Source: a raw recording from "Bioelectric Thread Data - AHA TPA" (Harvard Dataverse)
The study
Bioelectric threads are fibrin threads seeded with human iPSC-derived cardiomyocytes (WTC-GCaMP6f line), meant to carry excitation between pieces of heart tissue. Here one isolated, Langendorff-perfused healthy rat heart received three sutures in turn.

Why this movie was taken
It is one of repeated, non-independent trials on that heart, collected to test delivery of the thread by suturing. The left ventricle is filmed with suture 1 in place; no stimuli are on the trigger channel. Four panels show one field: raw grey at left, change at right (black-purple-orange-pale yellow). Camera order is inferred. Dyes: di-4-ANEPPS and RH237. Top, long-wavelength camera, -dF/F 0-2.5%, bright = depolarised, but much affected by motion. Bottom, green camera, dF/F 0-2.5%: heart-wide brightening would be di-4-ANEPPS voltage; GCaMP6f calcium can come only from the human cells. 512 frames of 16 ms (averaged from 2 ms), 0-8.19 s, the whole recording. Change is against a running baseline (0.4 s top, 1.2 s bottom), lightly smoothed and damped in dim areas. Motion is uncorrected, glow beside tissue can be scattered light, scale is unknown, and use of a contraction blocker is not recorded.

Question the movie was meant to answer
Without pacing, what signal changes, if any, appear in the heart and sutured thread, where and when, and could they be motion?

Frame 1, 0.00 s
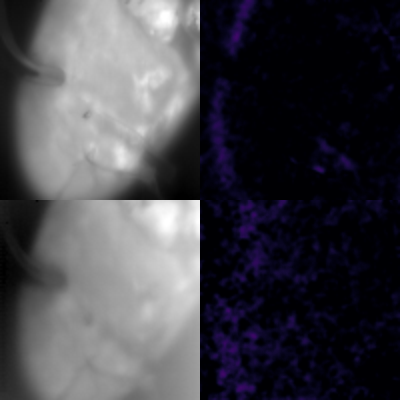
The rat left ventricle is between beats, or at least not in the middle of a strong depolarisation, as the recording opens. In a perfused heart like this one, pacemaker cells normally start each beat, and the impulse spreads through the conduction system and then from myocyte to myocyte through gap junctions. Sodium and calcium currents depolarise the membrane, and calcium release then drives contraction. With no stimuli logged, any rhythm should be the heart's own.

The sutured thread adds fibrin carrying human cardiomyocytes, the only possible source of GCaMP6f calcium signal. A small dark pit and fine lines in the lower ventricle may mark the suture path, though I cannot tell thread from vessel or surface crease here. A curved probe or tube indents the ventricular margin; its role is not stated.

The long-wavelength voltage signal is almost absent over the ventricular wall. Its faint traces follow the free margin and the sharply textured lower tissue, where slight movement of the wall would shift brightness without any voltage change. The green channel shows only weak, patchy speckle, somewhat denser toward the probe side, with no coherent wave and no thread-shaped signal. Human-cell activity is therefore not evident yet; one frame cannot establish whether the heart is beating.

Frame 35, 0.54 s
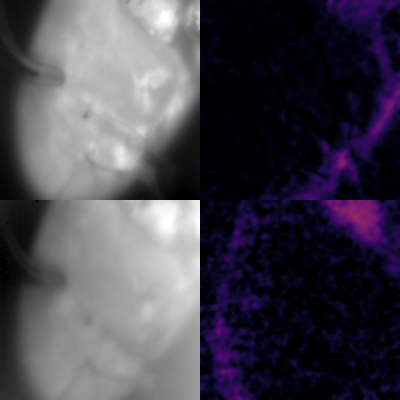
The heart is beating on its own, and the current frame catches the atrium firing just before the ventricle. The green signal has risen in the tissue at the heart's base, likely atrial appendage, while the ventricular wall is still dark. The same tissue lit at 0.16 s and the ventricular wall followed by 0.19 s, a lag of about 35 ms that fits atrioventricular nodal delay. The repeat after about 0.38 s suggests roughly 155 beats per minute, slow for a perfused rat heart (about 310 per minute in one spontaneously beating series, PMC3953749).

The ventricular flash was probably di-4-ANEPPS voltage. It covered the wall almost at once, coincided with a weak, diffuse long-wavelength rise, halved within about 20 ms and had nearly gone by 0.26 s, consistent with the rat's brief action potential. The free-margin signal peaked later, near 0.30 s, as contraction would. The opposite margin, bright now and building since 0.45 s, probably reflects wall movement during filling. No separate thread signal appears, so human-cell activity remains undetected.

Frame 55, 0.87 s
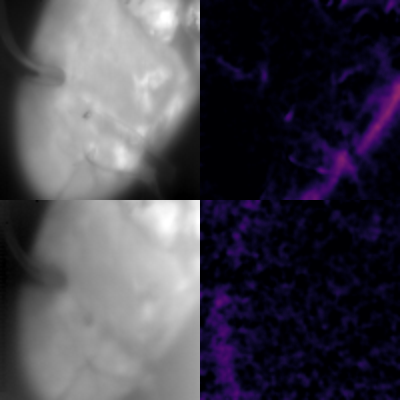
The ventricle fired on schedule, about 35 ms after the atrial-side tissue, and by now is back at rest and probably filling again. Its green signal swept the wall at 0.59 s, about 0.40 s after the previous beat, which supports atrium-to-ventricle conduction at a steady rhythm. Green fluorescence rose as long-wavelength fluorescence fell; uniform motion or changing illumination would tend to shift both the same way, so this was mainly voltage. It had nearly vanished by 0.66 s, as expected for the rat's fast repolarisation.

Contraction followed: the free margin beside the probe brightened at 0.71 s and faded by 0.82 s, with the ventricular green signal already gone. The opposite margin is bright again, along with the edge of the pit, which fits wall displacement.

The textured lower tissue flashed weakly, perhaps because of fat, poor dye loading or suture injury. Human cardiomyocyte calcium transients usually outlast a rat action potential, but no thread-shaped green signal lingers.

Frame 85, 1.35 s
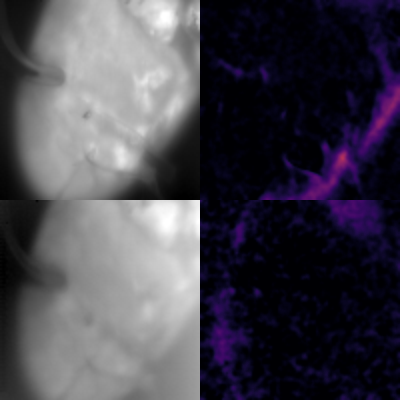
The heart completes a third recorded beat and starts the next: atrial-side tissue depolarises at 0.95 s, the ventricular wall by 1.03 s, and the atrial side again now. The roughly 0.4 s interval and fixed order support intrinsic 1:1 conduction from atrium to ventricle.

Contraction then displaces the heart. At 1.11 s, with the ventricular voltage flash gone, the probe-side margin loses fluorescence in both channels (a loss reads as a rise in the inverted long-wavelength channel), while the opposite margin gains it. Since true voltage should drive the two channels in opposite directions, the wall is probably pulling inward or swinging away from the probe, then returning by 1.27 s as the muscle relaxes.

A thin curved line in the lower tissue stays visible in the long-wavelength channel and is strongest at 1.19 s. It follows a visible crease and has no green counterpart, so it is probably a moving edge rather than GCaMP6f activity in the thread.

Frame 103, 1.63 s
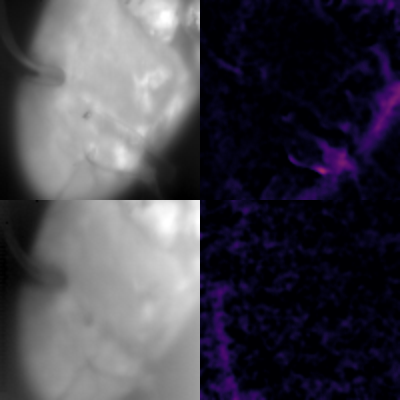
The ventricle answers the atrial-side activation with a fourth beat, then contracts, relaxes and is probably refilling now. At 1.36 s activation is caught part-way: a band across the upper and middle wall and the lower free margin have risen, while the wall strip nearest the base and the textured tissue lag. One sample later, at 1.38 s, the whole wall is depolarised, again about 35 ms after the atrial side. The early areas are probably where excitation from the conduction system first reaches the epicardium. Green rises while the inverted long-wavelength signal rises faintly, so voltage remains the best explanation. The four ventricular flashes average about 0.39 s apart, or roughly 150 beats per minute.

By 1.44 s the membrane has mostly repolarised, yet the probe-side margin stays displaced until 1.54 s, since calcium-driven contraction outlasts the brief action potential. By 1.59 s that margin regains green fluorescence as the opposite margin loses long-wavelength fluorescence, consistent with the heart swinging back as it relaxes.

The lower crease stays visible through contraction and relaxation, without a lasting green counterpart, so movement still explains it better than thread activity.

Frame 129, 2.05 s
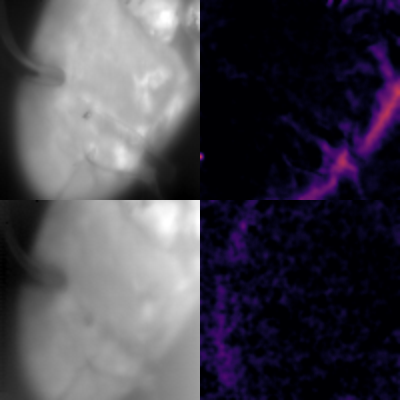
The ventricle fires a fifth spontaneous beat, contracts, and by now has relaxed and is probably near the end of filling. Atrial-side tissue depolarises at 1.73 s and the ventricular wall at 1.76 s, so conduction stays 1:1 and the interval near 0.39 s.

This beat separates voltage from motion well. At the flash the opposite margin still holds its relaxed-phase signal, so the membrane depolarises before the wall visibly moves. Only by 1.84 s, with the green flash down to faint residue, does the probe-side margin shift. It stays shifted at 1.91 s and has returned by 1.99 s. That lag fits the steps between excitation and shortening: L-type calcium entry, sarcoplasmic calcium release and crossbridge cycling.

The lower textured tissue and crease again flash weakly, and no local green signal outlasts the beat there. Thread calcium therefore remains undetected, though a brief transient could be hidden beneath the ventricular flash.

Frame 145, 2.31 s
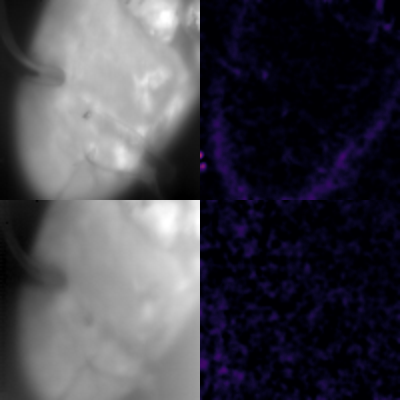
The heart completes a sixth spontaneous beat and is probably relaxing now. Atrial-side tissue depolarises by 2.13 s, and the ventricular wall follows by 2.16 s. The 0.40 s interval and roughly 35 ms lag support steady 1:1 atrioventricular conduction. Only a faint diffuse green residue remains at 2.23 s and none by 2.26 s, as expected when transient outward potassium current rapidly repolarises rat myocytes.

Voltage and motion separate less cleanly than last beat: at the flash, the probe-side margin already shows a strong long-wavelength signal and the opposite margin has lost its own, so some wall movement may already be mixed in. At 2.26 s, with the green flash gone, both margins lose long-wavelength fluorescence together. That fits the ventricle narrowing and lifting slightly toward its base as it contracts, not only swinging sideways. Both signals are fading by 2.31 s.

No local green signal outlasts the beat, so thread calcium remains undetected.

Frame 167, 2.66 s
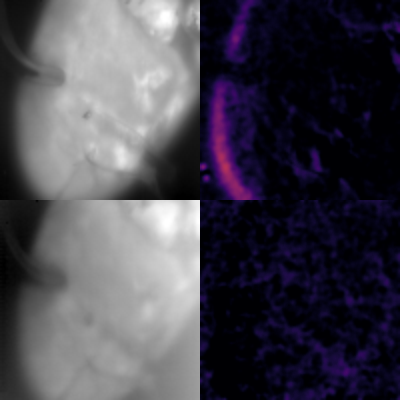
The ventricle fires a seventh spontaneous beat and is probably contracting now. Atrial-side tissue depolarises at 2.52 s and the ventricular wall at 2.55 s, keeping the average interval at 0.39 s. Opposite changes in the two channels again support voltage. The opposite margin still holds its signal from 2.48 s, so excitation again precedes visible wall movement.

By 2.60 s only a diffuse green residue remains as the myocytes repolarise. The probe-side margin shifts strongly by 2.66 s, losing long-wavelength fluorescence while its green signal is also low, which fits shortening after repolarisation. The shifted band breaks at the probe, perhaps because the probe restrains or hides the wall there.

The lower textured tissue flashes weakly in both channels, so fewer responsive or well-stained myocytes are plausible. A faint green patch there now barely exceeds the speckle and lies beside moving crease edges, so it is not convincing thread calcium.

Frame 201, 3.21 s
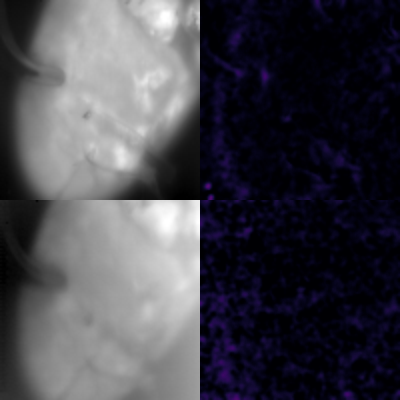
The heart completes an eighth spontaneous beat and has now largely relaxed, with both margins quiet and only a weak green remnant along the probe side. Atrial-side tissue depolarises at 2.92 s and the ventricular wall by 2.97 s, keeping the average interval at 0.39 s. Green again rises while long-wavelength fluorescence falls, and only a faint green residue remains at 3.01 s.

Contrary to my claim that excitation precedes visible wall movement, here the margins change at 2.92 s, before the ventricle fires: the opposite margin loses its signal and the probe side gains one. Atrial contraction may be topping up or tugging the ventricle, but movement not locked to the beat is possible. The probe side shifts more strongly at 3.01 s, after the flash; by 3.06 s both margins and the lower edge lose long-wavelength fluorescence together, supporting whole-ventricle narrowing.

The textured lower tissue again responds weakly, and no thread-shaped calcium signal follows.

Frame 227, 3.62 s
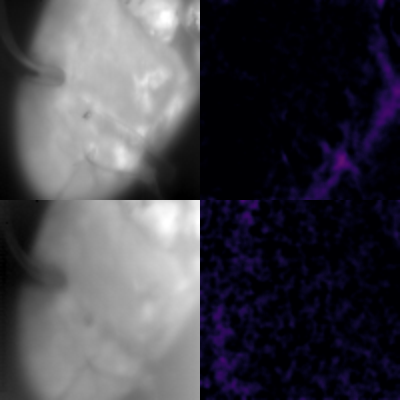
The ventricle fires a ninth spontaneous beat, contracts, and by now has relaxed and is probably filling. Atrial-side tissue depolarises at 3.30 s and the ventricular wall at 3.33 s, 0.38 s after the last beat, with green up and long-wavelength fluorescence down. Only faint, diffuse green remains by 3.41 s, while the probe-side margin has shifted; it stays displaced at 3.48 s and has returned by 3.56 s.

Now the opposite margin and lower edge lose long-wavelength fluorescence as green rises slightly along the probe side, consistent with the heart swinging back. At 3.27 s, before this beat, the opposite margin was nearly quiet, unlike at 2.48 s. Excitation is therefore steadier than movement, so filling, tethering or perfusion pressure may vary the swing.

The flash is weak over a bright, textured patch near the opposite margin, where fat or constant background fluorescence could dilute the voltage signal. No thread-shaped calcium signal appears.

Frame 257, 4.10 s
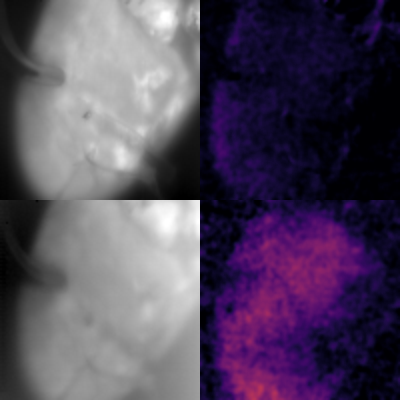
The heart completes a tenth spontaneous beat and is firing an eleventh. In the tenth, atrial-side tissue depolarises by 3.70 s and the ventricular wall at 3.73 s; by 3.78 s only a fading, diffuse green residue is left. The eleventh follows 0.38 s later, so the rhythm holds. Its atrial-side tissue fired at 4.07 s and is already dark.

The ventricle is caught part-way through depolarising. Green has risen in a band across the upper and middle wall and at the lower free margin, while the wall strip nearest the base and the textured tissue lag, much as at 1.36 s; the whole wall responds one sample later. The repeat favours activation order over dye loading or motion. Long-wavelength fluorescence falls weakly and broadly over the same wall, again indicating voltage.

In the tenth beat, contraction outlasts the voltage: the probe-side margin is most displaced at 3.86 s, with the flash gone. A faint green patch near the pit then barely exceeds speckle and vanishes by 3.94 s. It appears in the same phase as the one at 2.66 s, so beat-locked motion remains likelier than thread calcium.

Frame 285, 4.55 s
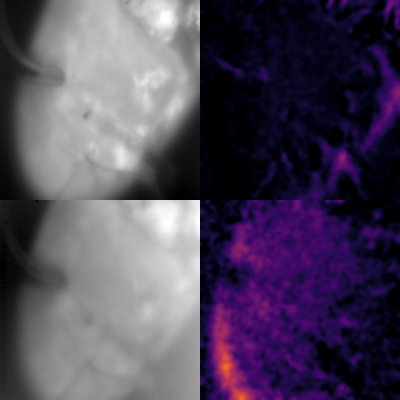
The heart finishes its eleventh spontaneous beat and fires a twelfth. Only faint green residue remains over the ventricle by 4.18 s, so the myocytes have largely repolarised. By 4.25 s both margins and the lower edge lose long-wavelength fluorescence together, supporting ventricular narrowing with a slight lift toward the base, and the heart is nearly quiet by 4.41 s.

Atrial-side tissue depolarises on schedule at 4.47 s and the ventricle at 4.50 s, 0.38 s after the last beat, so there is no slowing. The wall is already repolarising now, which is why its green signal is weaker than at 4.10 s.

Voltage and motion overlap here. Mid-wall green is still raised and long-wavelength fluorescence still faintly low, indicating voltage. The intense green probe-side margin lacks that opposite change, and the opposite margin loses long-wavelength fluorescence; a brief shift toward the probe probably adds to it. The lower-edge long-wavelength spot has no matching green rise, so it is unconvincing as thread calcium.

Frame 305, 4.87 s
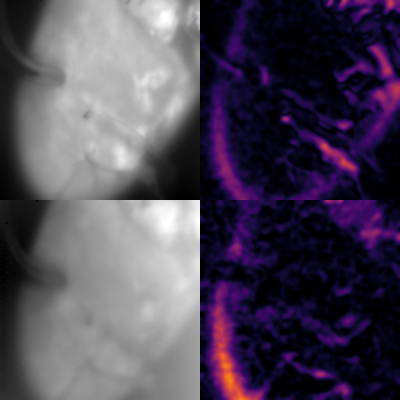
The ventricle repolarises and contracts after its twelfth spontaneous beat and relaxes, and atrial-side tissue now begins a thirteenth beat. The green ventricular flash is gone by 4.60 s, while the probe-side margin loses long-wavelength fluorescence. The atrial side fires about 0.39 s after its last activation, with the ventricle still dark, so the rhythm is steady.

The heart's position hardly differs from its previous relaxations until about 4.82 s. Only then does the whole preparation begin to shift, lifting toward the base as the probe-side margin moves away from the probe, and long-wavelength edges light along the pit, texture and both margins. This begins around atrial firing, but its extent suggests an added push or release, such as a change in perfusion, filling or tethering.

The green glow along the probe-side margin and a line at the lower crease from about 4.66 s are not new signals. The underlying green fluorescence there is the same as between the two previous beats; the reference level used for display has dropped beneath it. The crease line is therefore neither thread calcium nor a real movement, and the long-wavelength streak along the pit and textured edge fits the shift now starting.

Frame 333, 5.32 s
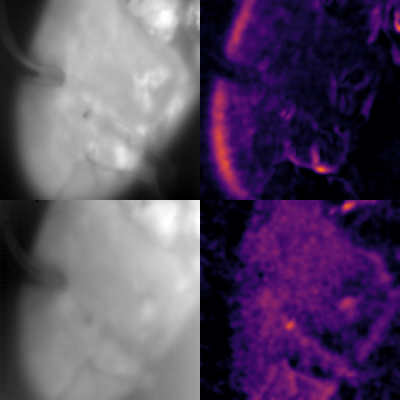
The ventricle completes a thirteenth spontaneous beat and has fired a fourteenth. Its wall depolarises at 4.90 s and again at 5.29 s, with atrial-side tissue firing just before at 5.25 s, so the average interval remains 0.39 s. The wall is already repolarising now. Green rose at the flash as long-wavelength fluorescence fell, supporting voltage.

Meanwhile the whole heart is pushed further from its usual position. It lifts toward the base from about 4.9 s, and the probe-side margin moves away from the probe until about 5.27 s, together by less than half a percent of the field width. The shift builds across a full beat and is several times the usual swing, so contraction alone cannot explain it; perfusion, filling or tethering probably changed.

The most thread-like green signal so far appears with it: a line from the pit along the textured edge, visible by 5.13 s, strongest at 5.25 s before the flash, and still present now. Its brightness follows the wall's displacement almost exactly, at about the size expected from bright and dark texture sliding past, and the long-wavelength fluorescence along it rises too. Movement explains it without thread calcium.

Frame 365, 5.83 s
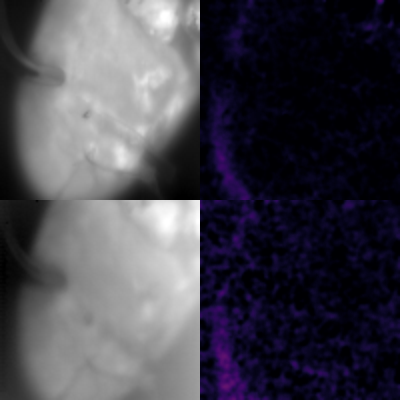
The ventricle contracts and relaxes after its fourteenth spontaneous beat, then fires a fifteenth that gives the cleanest voltage evidence so far. By 5.45 s the green flash is gone and both margins and the lower edge have lost long-wavelength fluorescence, as the heart swings back toward the probe after its unusual displacement; any narrowing is hidden beneath that return. Part of the displacement remains. Atrial-side tissue depolarises at 5.64 s, and the ventricular wall follows by 5.69 s. With the margins nearly still, green rises strongly as long-wavelength fluorescence falls across the same wall, both changes weakest in the textured tissue; motion is unlikely to produce that match.

The myocytes have mostly repolarised by 5.74 s, and only slight probe-side displacement follows. The swing is much smaller than the earlier displacement despite a strong flash, so an influence beyond contraction set the earlier one.

The thread-like green line has nearly faded by 5.45 s as the wall returns. A spot at the pit fades alongside one in the textured patch, and the line does not return with this beat. It left as the displacement did, which favours movement over thread calcium.

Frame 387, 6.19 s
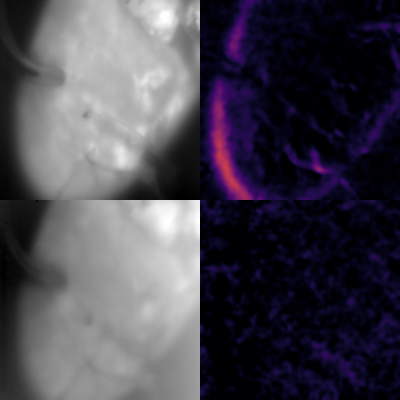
The ventricle finishes filling, fires a sixteenth spontaneous beat and is contracting now. Atrial-side tissue depolarises at 6.04 s and the ventricular wall strongly at 6.07 s, 0.38 s after the last beat, while green and long-wavelength fluorescence again change in opposite directions over the same wall. Only a diffuse green residue remains at 6.12 s and none now, consistent with fast repolarisation.

The wall moves before and after this flash. By 5.95 s the opposite margin loses long-wavelength fluorescence, probably a late-filling shift, and it recovers as the ventricle fires. Now both margins and the lower crease lose it, fitting narrowing after repolarisation.

The flash stays weak in the textured lower tissue, much as at 5.69 s, so a fixed property such as fat, staining or injury explains it better than changing activation timing. The crease shows no matching green line, and the faint green patch nearby barely exceeds speckle, so thread calcium remains undetected.

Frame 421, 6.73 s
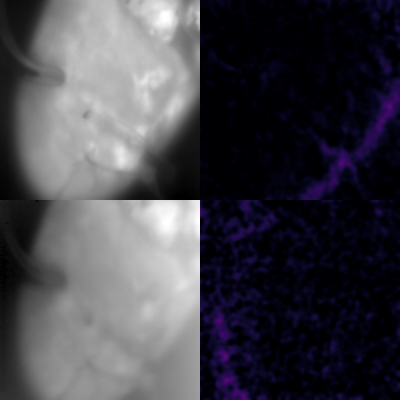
The heart relaxes from its sixteenth spontaneous beat, fires a seventeenth, and is probably refilling now. Atrial-side tissue depolarises at 6.44 s and the ventricular wall by 6.49 s, keeping the average interval at 0.39 s. Green rises across the wall as long-wavelength fluorescence falls, both weakly in the textured lower tissue; by 6.54 s only faint green residue remains as the myocytes repolarise.

The probe now acts as an accidental motion control. Its edge and tip give a long-wavelength signal at 6.44 and 6.54 s, yet it has no excitable membrane, so the heart is probably nudging it around the beat. The probe-side margin shifts at 6.59 s, much less than at 6.19 s, so contraction still moves the wall variably.

Now the opposite margin and lower edge lose long-wavelength fluorescence while green rises faintly along the probe side. The same pattern appeared at 6.35 s, at a similar delay after the previous flash, supporting a beat-locked swing back. No thread-shaped green signal appears.

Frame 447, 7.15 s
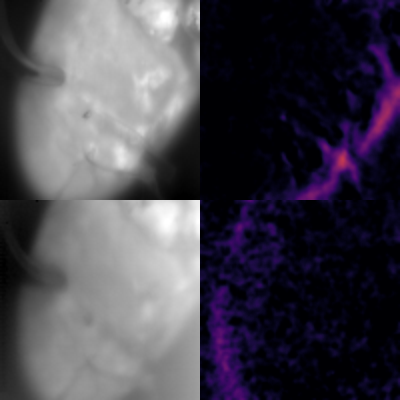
The heart completes an eighteenth spontaneous beat and has probably relaxed into filling again. Atrial-side tissue depolarises at 6.82 s and the ventricular wall at 6.86 s, 0.39 s after the last flash, with green up and long-wavelength fluorescence down over much of the same wall. By 6.94 s only a trace of green remains, yet the probe-side margin has shifted strongly, and it stays displaced at 7.00 s. The opposite margin changes little in those frames, so this beat looks more like a sideways swing than the two-sided narrowing of 6.19 s.

By 7.08 s the swing has reversed and is still held now, further than at 6.73 s. In rat myocytes, rapid calcium reuptake by the sarcoplasmic reticulum pump, SERCA, drives relaxation, which probably sets this timing; filling or tethering may set its extent.

The crease lights in the long-wavelength channel at 7.00 s without a matching green line, so movement explains it better than thread calcium.

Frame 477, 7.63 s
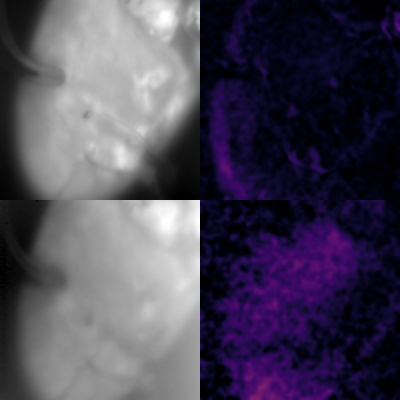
The heart finishes a nineteenth spontaneous beat and is firing a twentieth, with its rhythm still averaging 0.39 s. In the nineteenth, atrial-side tissue peaks at 7.21 s and the ventricle at 7.24 s; by 7.31 s only the diffuse tail of the flash remains.

Now the ventricle is caught part-way through depolarising. Green has risen in a band across the upper and middle wall and at the lower free margin, and less between them, in the strip nearest the base and in the textured tissue. Long-wavelength fluorescence falls faintly across the wall, supporting voltage. The same areas led at 1.36 and 4.10 s, so this is a repeatable activation order rather than motion in one beat. The early areas could be epicardial breakthroughs from the conduction system; in mouse left ventricles the first breakthrough is usually apical and less often higher on the free wall (PMC7957598).

The probe-side margin again shifts before the ventricle fires, by 7.23 s, so atrial contraction remains a plausible cause. Both margins and the crease then lose long-wavelength fluorescence at 7.39 s, as narrowing would produce, and the wall swings back by 7.47 s. The crease has no green counterpart, so thread calcium remains undetected.

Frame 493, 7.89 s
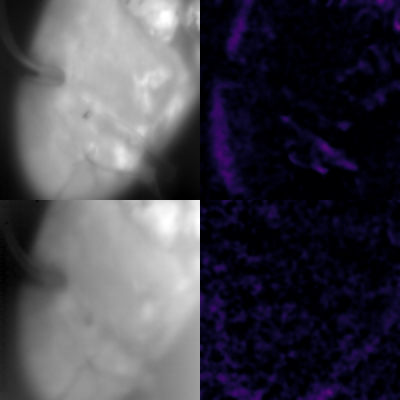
The ventricle completes its twentieth spontaneous beat, contracts and has largely relaxed. Its depolarisation, regional at 7.63 s, fills the whole wall within one sample and peaks at 7.64 s, with the upper, middle and lower wall all strong. By 7.68 s the signal is already fading: the myocytes repolarise, and green is spread diffusely over the wall. The early lead of the upper band and lower margin is gone at the peak, which favours activation timing over fixed staining, perhaps early epicardial breakthroughs. The textured tissue stays weak even at the peak, as a fixed property would predict. Only diffuse residue remains at 7.71 s.

Contraction follows: the probe-side margin shifts most at 7.76 s, with the opposite margin and crease, and swings back by 7.84 s. Now the probe side has shifted again, with atrial-side green dark and the next beat not due until about 8.0 s. Atrial contraction cannot explain this shift; recoil, filling or tethering could reverse the wall instead.

The pit-to-edge line reappears in the long-wavelength channel without a matching green line, again favouring movement over thread calcium.

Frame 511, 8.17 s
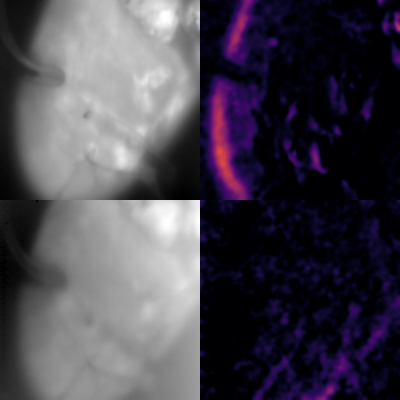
The ventricle fires its twenty-first spontaneous beat, repolarises and is contracting as the recording ends. Atrial-side tissue depolarises at 7.99 s and the ventricular wall at 8.03 s, so the average interval since 0.19 s is still 0.39 s. Green rises as long-wavelength fluorescence falls across the same wall, both weakly in the textured tissue, while the opposite margin still holds its relaxed-phase signal: excitation again precedes the main wall movement. Diffuse green remains at 8.08 s and is nearly gone by 8.13 s, while probe-side displacement keeps growing until now.

The weak shift at 7.89 s had reversed by 7.93 s, so brief recoil explains it better than slow filling or drift.

Faint green lines now follow the lower surface lines and opposite margin. They appear together as the wall moves, favouring motion over thread calcium. Overall, the movie shows a regularly beating host ventricle, but no convincing human-cell signal and no evidence that the thread conducts.

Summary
The rat heart drives itself. Atrial-side tissue depolarises before every one of 21 ventricular beats, and the ventricle follows 32-38 ms later, consistent with atrioventricular nodal delay. The beats run from 0.19 to 8.03 s, 0.39 s apart (about 153 per minute) and steady within about 5 ms, with no dropped or extra beats. That is slow for a perfused rat heart (about 310 per minute in one series, PMC3953749).

Each activation crosses the wall within about 16 ms, halves in about 20 ms and is nearly gone in 80 ms, consistent with rapid repolarisation by potassium currents. Calcium-driven contraction outlasts the voltage: the wall is most displaced about 0.1 s after the flash, mainly as a sideways swing with a smaller narrowing and lift, then swings back. The swing varies, and one larger whole-heart displacement runs from about 4.8 to 5.5 s, while the rhythm stays steady. No thread-shaped signal separable from movement appears.

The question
The movie answers this partly. It is clear for the host: without pacing, spontaneous depolarisations cross the ventricular wall every 0.39 s. Green rises while long-wavelength fluorescence falls over the same wall, most cleanly at 5.69 s with the margins nearly still, so motion is an unlikely main cause. Margin and crease signals peak after repolarisation (6.19, 8.17 s) or during relaxation (2.05 s) and are mostly motion.

For the thread no signal is found. The best candidate, the pit-to-edge green line at 5.13-5.4 s, follows the measured displacement almost exactly, with the long-wavelength channel brightening along it too, so it is movement. The green crease and margin at 4.6-4.85 s have no matching change in the underlying fluorescence and come from the shifting reference level. Weak calcium could still hide beneath ventricular flashes, so thread conduction is neither shown nor excluded.

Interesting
First, activation follows a repeatable order: a band across the upper and middle wall and the lower free margin lead, and the strip nearest the base comes last (1.36, 4.10 and 7.63 s). Two other recordings of this sutured heart, at 5 and 8 ms, show the same early areas. They could be epicardial breakthroughs from the conduction system. Confidence in the order is fairly high, in its cause moderate. Activation maps from the original 2 ms data, averaged over beats, would test this.

Second, the textured lower tissue near the possible suture path gives under half the mid-wall voltage signal in every beat. Fat, poor staining or needle injury could explain it. The weakness is certain, the cause is not. The pre-suture recording I compared shows a different view, so matched imaging before and after suturing, then histology for fat, viability and human cells, is needed.

Third, the heartbeat accounts for only about half of the probe-side margin's sideways motion. A slower component near 1.2 per second adds to it, and the displacement at 4.8-5.5 s spans a whole beat. Perfusion pulsation, filling or tethering may move the heart without changing its pacing. Confidence is moderate. Recording perfusion and ventricular pressure, with and without a contraction blocker, would test it; a green line persisting under the blocker would reopen the case for thread calcium.

